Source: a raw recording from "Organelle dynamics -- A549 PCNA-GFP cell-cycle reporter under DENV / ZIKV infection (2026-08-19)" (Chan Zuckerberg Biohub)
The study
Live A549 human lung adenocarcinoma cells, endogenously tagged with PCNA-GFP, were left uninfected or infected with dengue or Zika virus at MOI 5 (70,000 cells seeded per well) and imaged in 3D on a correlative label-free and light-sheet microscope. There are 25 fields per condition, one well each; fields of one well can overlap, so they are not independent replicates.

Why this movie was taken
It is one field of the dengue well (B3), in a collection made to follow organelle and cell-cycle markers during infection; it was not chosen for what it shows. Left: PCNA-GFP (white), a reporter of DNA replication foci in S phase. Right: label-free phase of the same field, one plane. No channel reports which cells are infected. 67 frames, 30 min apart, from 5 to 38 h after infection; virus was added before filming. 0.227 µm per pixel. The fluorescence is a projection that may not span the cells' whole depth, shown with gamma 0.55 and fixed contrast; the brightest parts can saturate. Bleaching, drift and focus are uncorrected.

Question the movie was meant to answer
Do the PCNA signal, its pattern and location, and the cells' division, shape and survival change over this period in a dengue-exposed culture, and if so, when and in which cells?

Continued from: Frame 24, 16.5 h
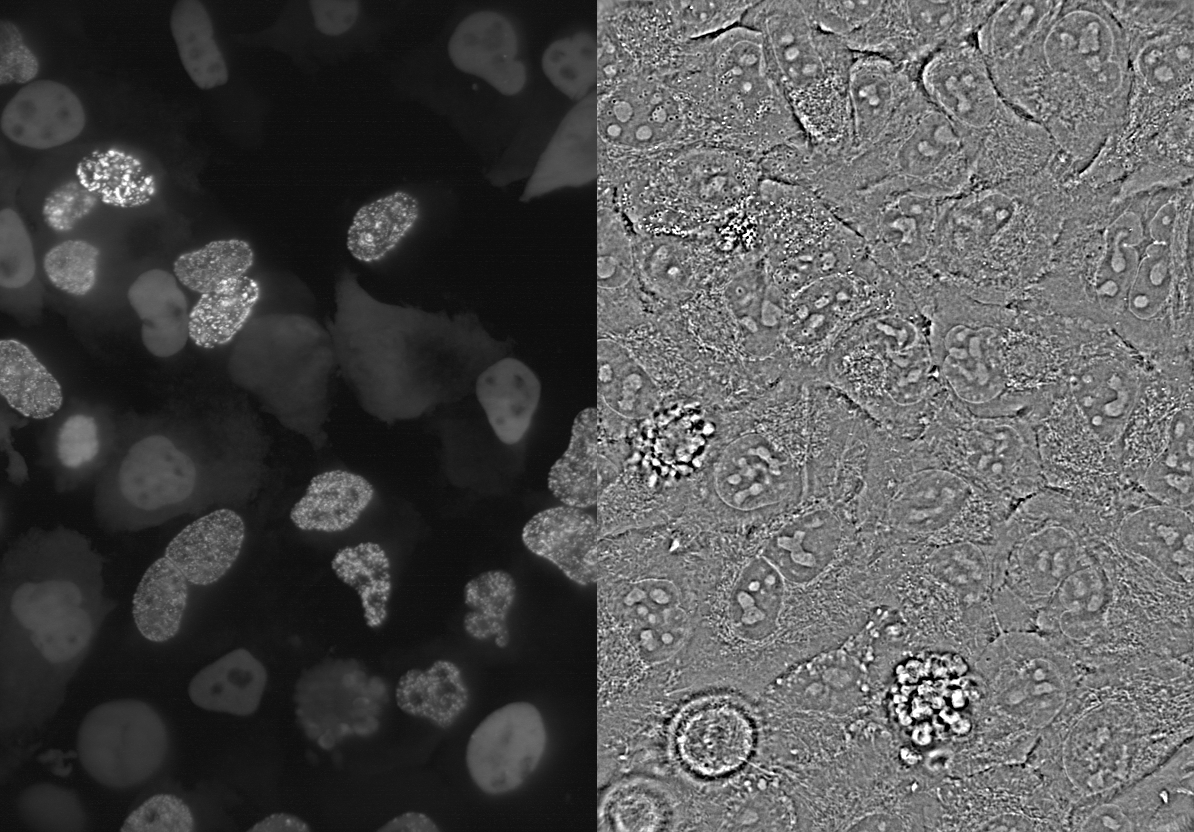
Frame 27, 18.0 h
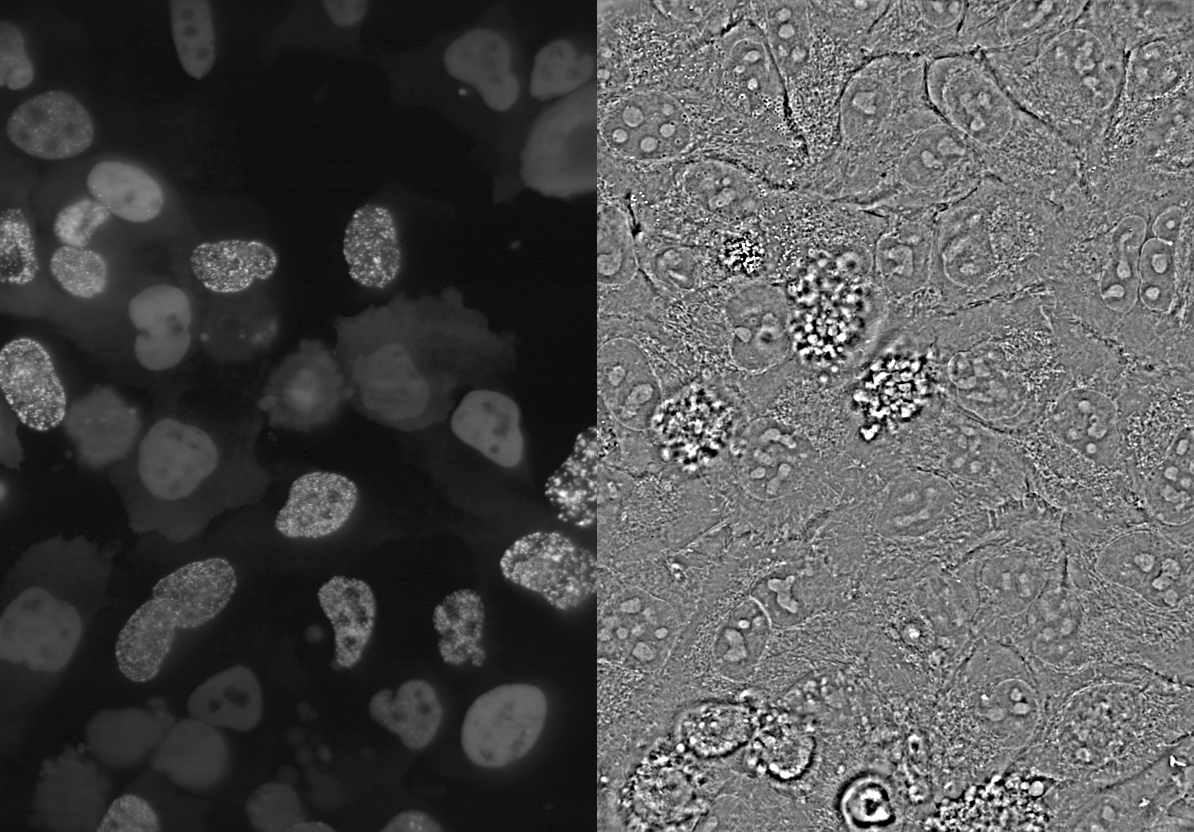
Death now strikes two adjacent cells in different states, while neighbours keep cycling. In the overlapping S-phase pair, the nucleus whose foci had just returned at 16.5 h collapses into two smooth, bright bodies by 17.0 h, its PCNA thinning to faint remnants by 18.0 h as the cell blebs. Its partner keeps replicating, so the two were probably separate cells. Beside them, a dim, spread cell, probably a daughter of the bilobed giant, retracts at 17.0 h and blebs by 17.5 h; its likely sister survives and slowly concentrates PCNA in its nucleus. The speed and blebbing again suggest apoptosis. Clustering could mean local spread of damage or infection, or chance.

The brightest nucleus in the left cluster finishes S: its coarse clumps become isolated spots by 17.0 h and vanish by 17.5 h. An upper-left nucleus gains fine foci. At the lower left, the cell that rounded at 16.5 h holds a metaphase-like band until 17.5 h and divides by 18.0 h. The cell at the edge, round since 13.5 h, instead blebs at 18.0 h without dividing, so about four and a half hours of rounding probably ended in death.

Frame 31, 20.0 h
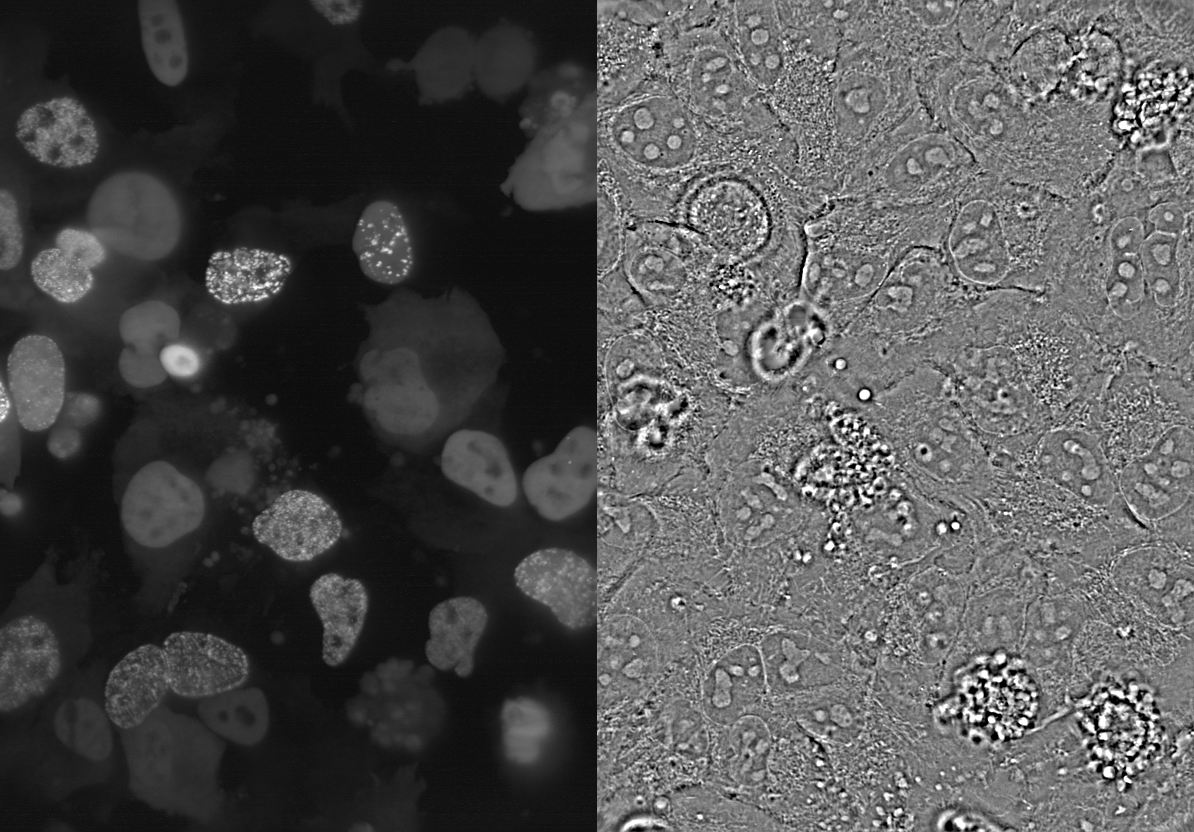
Division and death now occur side by side. At the upper right, one smooth nucleus is intact at 19.0 h; its cell rounds by 19.5 h and becomes two daughters by 20.0 h, with dim PCNA as after earlier divisions. It is the nucleus that cleared its foci at 16.0 h, so its G2 lasted about 3 h, longer than the early 1–2 h. Its smooth neighbour goes from intact to a blebbing mass with dispersed PCNA by 19.5 h. The left-cluster cell that finished S at 17.5 h rounds up at 20.0 h, PCNA spread throughout, so it has probably entered mitosis.

At the lower right, a lobed nucleus loses its foci by about 18.5 h without passing through coarse clusters. Its cell blebs at 19.5 h and its PCNA disperses by 20.0 h, so replication may have stopped early. The bright, smooth nucleus beside it collapses by 20.0 h. Death again strikes neighbours, though infection remains unproven as the cause.

The right-edge nucleus clears coarse late-S clusters by 19.0 h and probably enters G2. The left-edge one drops from dense foci to faint speckles within half an hour, without a coarse stage, so completion is less certain. New S entries continue: an upper-edge nucleus by 18.5 h, and a large lower-left nucleus, probably a daughter of the rounder giant, by 20.0 h.

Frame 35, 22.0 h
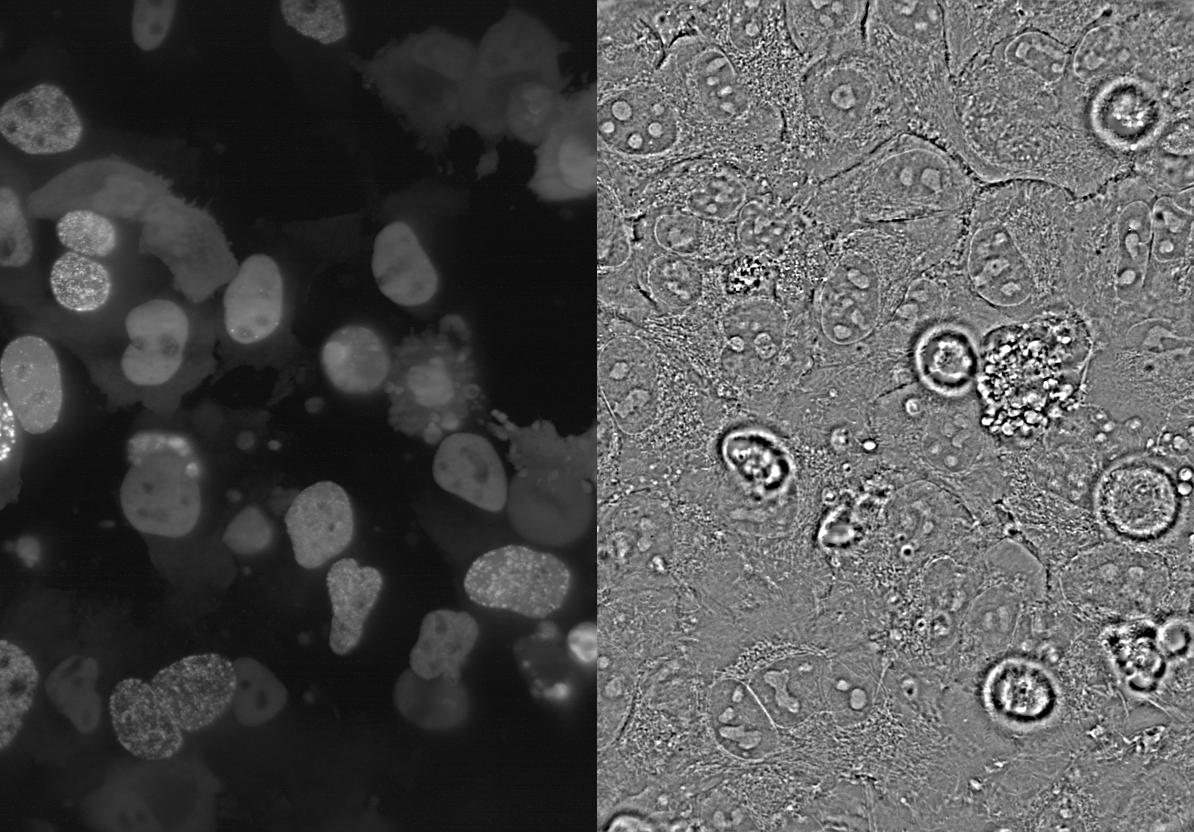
Cycling and death continue together. The left-cluster cell that rounded at 20.0 h was in mitosis, with two daughters by 20.5 h that flatten while PCNA is only weakly nuclear. The right-edge cell, clear of foci since 19.0 h, keeps an intact nucleus until 21.0 h. By 21.5 h it is round with PCNA throughout, so it has probably entered mitosis, though it is undivided at 22.0 h. Two late-S nuclei finish copying: one loses its spots by 20.5 h, and the other, the surviving partner of the overlapping pair, shrinks from bright clusters at 21.0 h to a few points at 21.5 h.

A central nucleus differs. One of the sisters from the first division, in S since 12.5 h, it fades from dense foci at 20.5 h to nearly smooth at 22.0 h without a clear coarse stage, suggesting early replication arrest or a missed late stage. Its sister begins to fade too.

A dim, spread cell dies, intact at 21.5 h but blebbing at 22.0 h. It is probably the second daughter of the bilobed giant, so both died within about eight hours of their division, and this one never fully refilled its nucleus. Several earlier blebbing cells become smooth spheres, probably swelling in secondary necrosis, so rounding alone does not mean mitosis.

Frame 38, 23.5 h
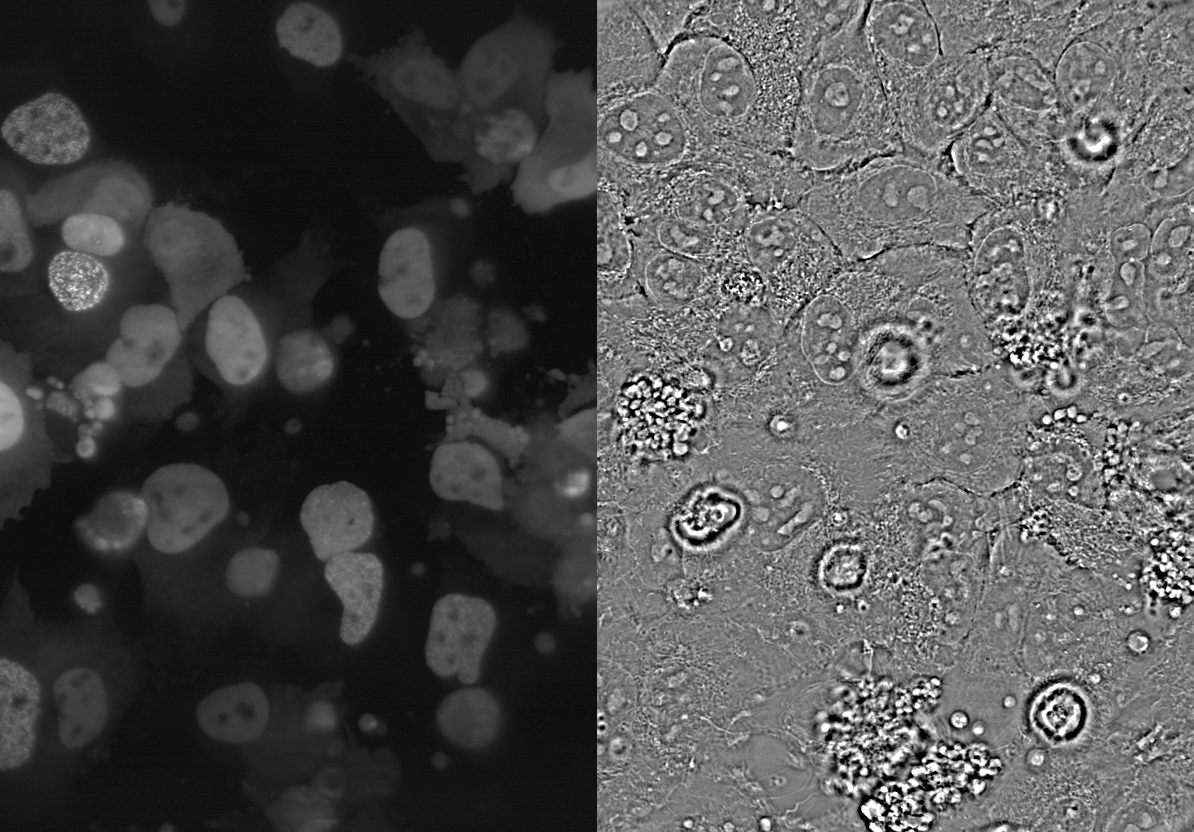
Death now takes cells straight out of S phase, while others still divide. The lower-right nucleus is full of PCNA foci at 22.0 h and by 22.5 h is a bright, collapsed mass in a blebbing cell. The large lower-left pair still holds foci, though dimmer, at 22.5 h; both are lost by 23.0 h, beside a large blebbing mass. This pair entered S at 8.5–9.0 h and kept fine foci for about 14 h without coarsening. In HeLa cells S takes about 7 h, and mild replication stress holds cells in a similar fine-foci state for some 15 h (PMC3447815), so this pair's replication was probably slowed. At the left edge, the nucleus left with faint speckles since 19.0 h condenses by 23.0 h and fragments by 23.5 h. The speed and blebbing again suggest apoptosis, its trigger unknown.

The right-edge cell, round since 21.5 h with a faint metaphase-like band, is replaced by two smaller rounded cells at 23.0 h, so it probably divided, after a longer mitosis than the early ones. At the upper right, a cell with almost no PCNA signal is round at 22.5 h, two cells at 23.0 h, and two nucleolated daughters by 23.5 h.

In the left cluster, one nucleus clears its foci by 22.5 h, probably entering G2, while its partner's foci coarsen. The bright left-edge nucleus loses its clusters. The faded central nucleus stays intact, and the upper-edge nucleus fades to smooth without a coarse stage.

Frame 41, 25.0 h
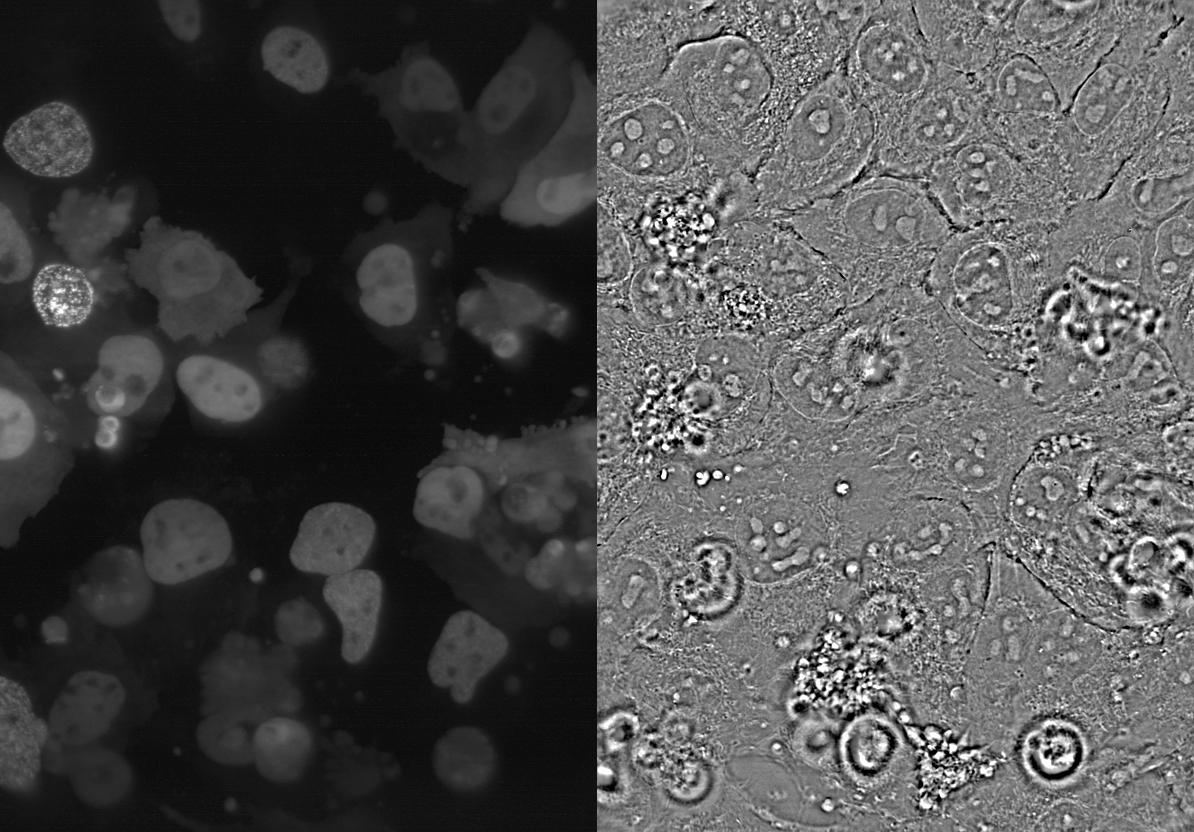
Death now takes a cell that had just finished replication. The left-cluster nucleus that cleared its foci by 22.5 h is smooth at 23.5 h, condenses and crumples by 24.0 h, and is a cluster of blebs by 24.5 h. Other cells here took about 1–3 h from S exit to mitosis, so it probably died in G2, without visible mitotic rounding. A dim, spread cell touching it, probably one daughter of the 20.5 h division, blebs over the same hour. A similar dim cell, perhaps its sister, survives.

Their S-phase neighbour stays healthy: its foci merge into brighter clusters, as in mid-to-late S. The upper-left nucleus also coarsens its foci slightly. The upper-edge nucleus stays smooth. A dim nucleus with nucleoli appears at 24.0 h where the right-edge cell had split, which supports that division. The upper-right daughters regain slightly clearer nuclear PCNA about five hours after division, so recovery is slow.

Apoptotic bodies now press against one intact nucleus, perhaps being engulfed by that cell. I see no new division. Neighbours still differ in fate, and infection status remains unknown.

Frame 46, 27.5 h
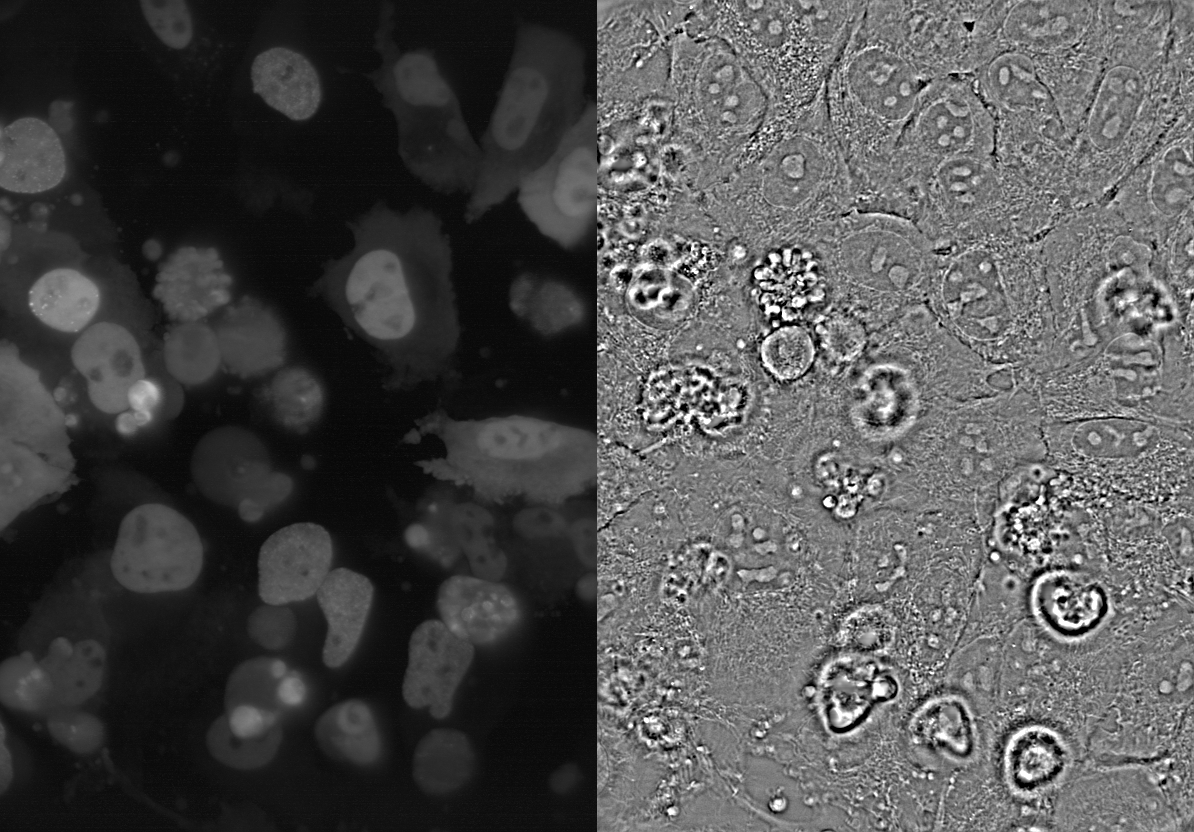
Division, S-phase exit and death all continue. Beside an older dead cell, the bright, smooth nucleus left of centre is intact at 26.0 h. By 26.5 h its cell is round with PCNA throughout, as expected after nuclear-envelope breakdown, and by 27.0 h it is two rounded daughters. It is the surviving partner of the overlapping S-phase pair, which lost its last spots at about 22.0 h, so its G2 lasted about 4.5 h, well beyond the early 1–2 h. At the left edge, the cell that cleared its clusters by 23.0 h rounds with diffuse PCNA at 26.5 h and is two spread cells by 27.5 h, probably a second division.

The left-cluster nucleus finishes copying: its clusters become fewer and larger by 27.0 h, then leave a bright, nearly smooth nucleus with a few spots at 27.5 h. The upper-left nucleus, in S since about 18 h, fades to smooth without a coarse stage. The upper-edge nucleus, smooth since 23.5 h, regains fine foci from 25.5 to 27.0 h. Since it had already spent 18.5–23.0 h in S, this looks more like paused replication restarting than a first S entry; DNA repair could also recruit PCNA.

The surviving dim daughter proposed earlier blebs by 26.0 h. A smooth nucleus at the right collapses by the same time. The nucleus pressed by apoptotic bodies stays intact, so this contact has not killed its cell.

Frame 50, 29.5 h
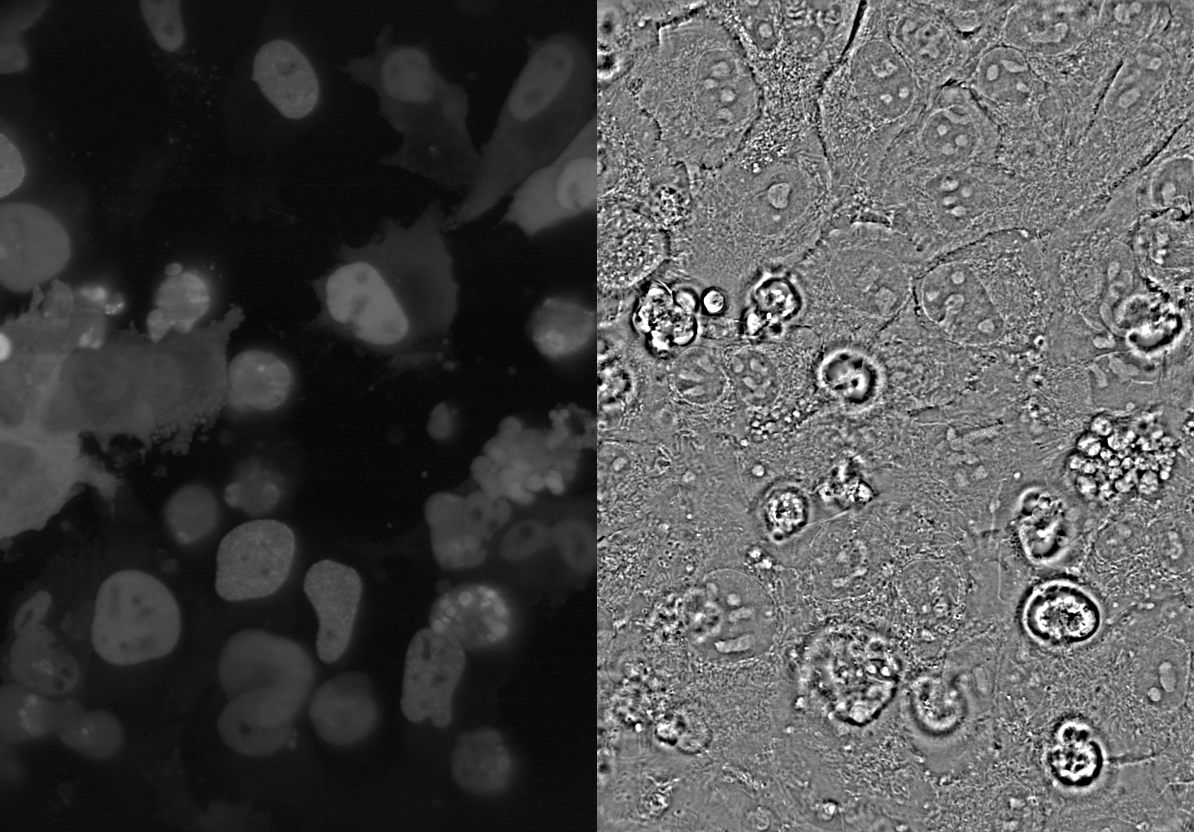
The left-of-centre division completes, but its daughters restore nuclear PCNA slowly. By 28.5 h both have flattened, and by 29.5 h phase shows nuclei with nucleoli in their place, while PCNA remains dim and mostly cytoplasmic. The left-cluster nucleus loses its last spots by 28.0 h, confirming the end of S. Its envelope appears intact at 29.0 h; by 29.5 h the cell is round with dimmer, spread PCNA, so it has probably entered mitosis, with no division yet.

Death is faster. The nucleus pressed by apoptotic bodies, smooth and outside S at 27.5 h, is a bright, crumpled mass by 28.0 h and fragments by 28.5 h, so its earlier survival was brief. At the right, a spread cell with PCNA in both nucleus and cytoplasm is still flat at 29.0 h but a mass of blebs at 29.5 h, consistent with apoptosis.

The lower-centre pair, the sisters whose foci faded at about 22 h, keep only a faint grain, about a third of the contrast of their S-phase foci and little above that of smooth nuclei. They show neither clear replication nor mitosis. The upper-edge nucleus fades to smooth again by 29.0 h.

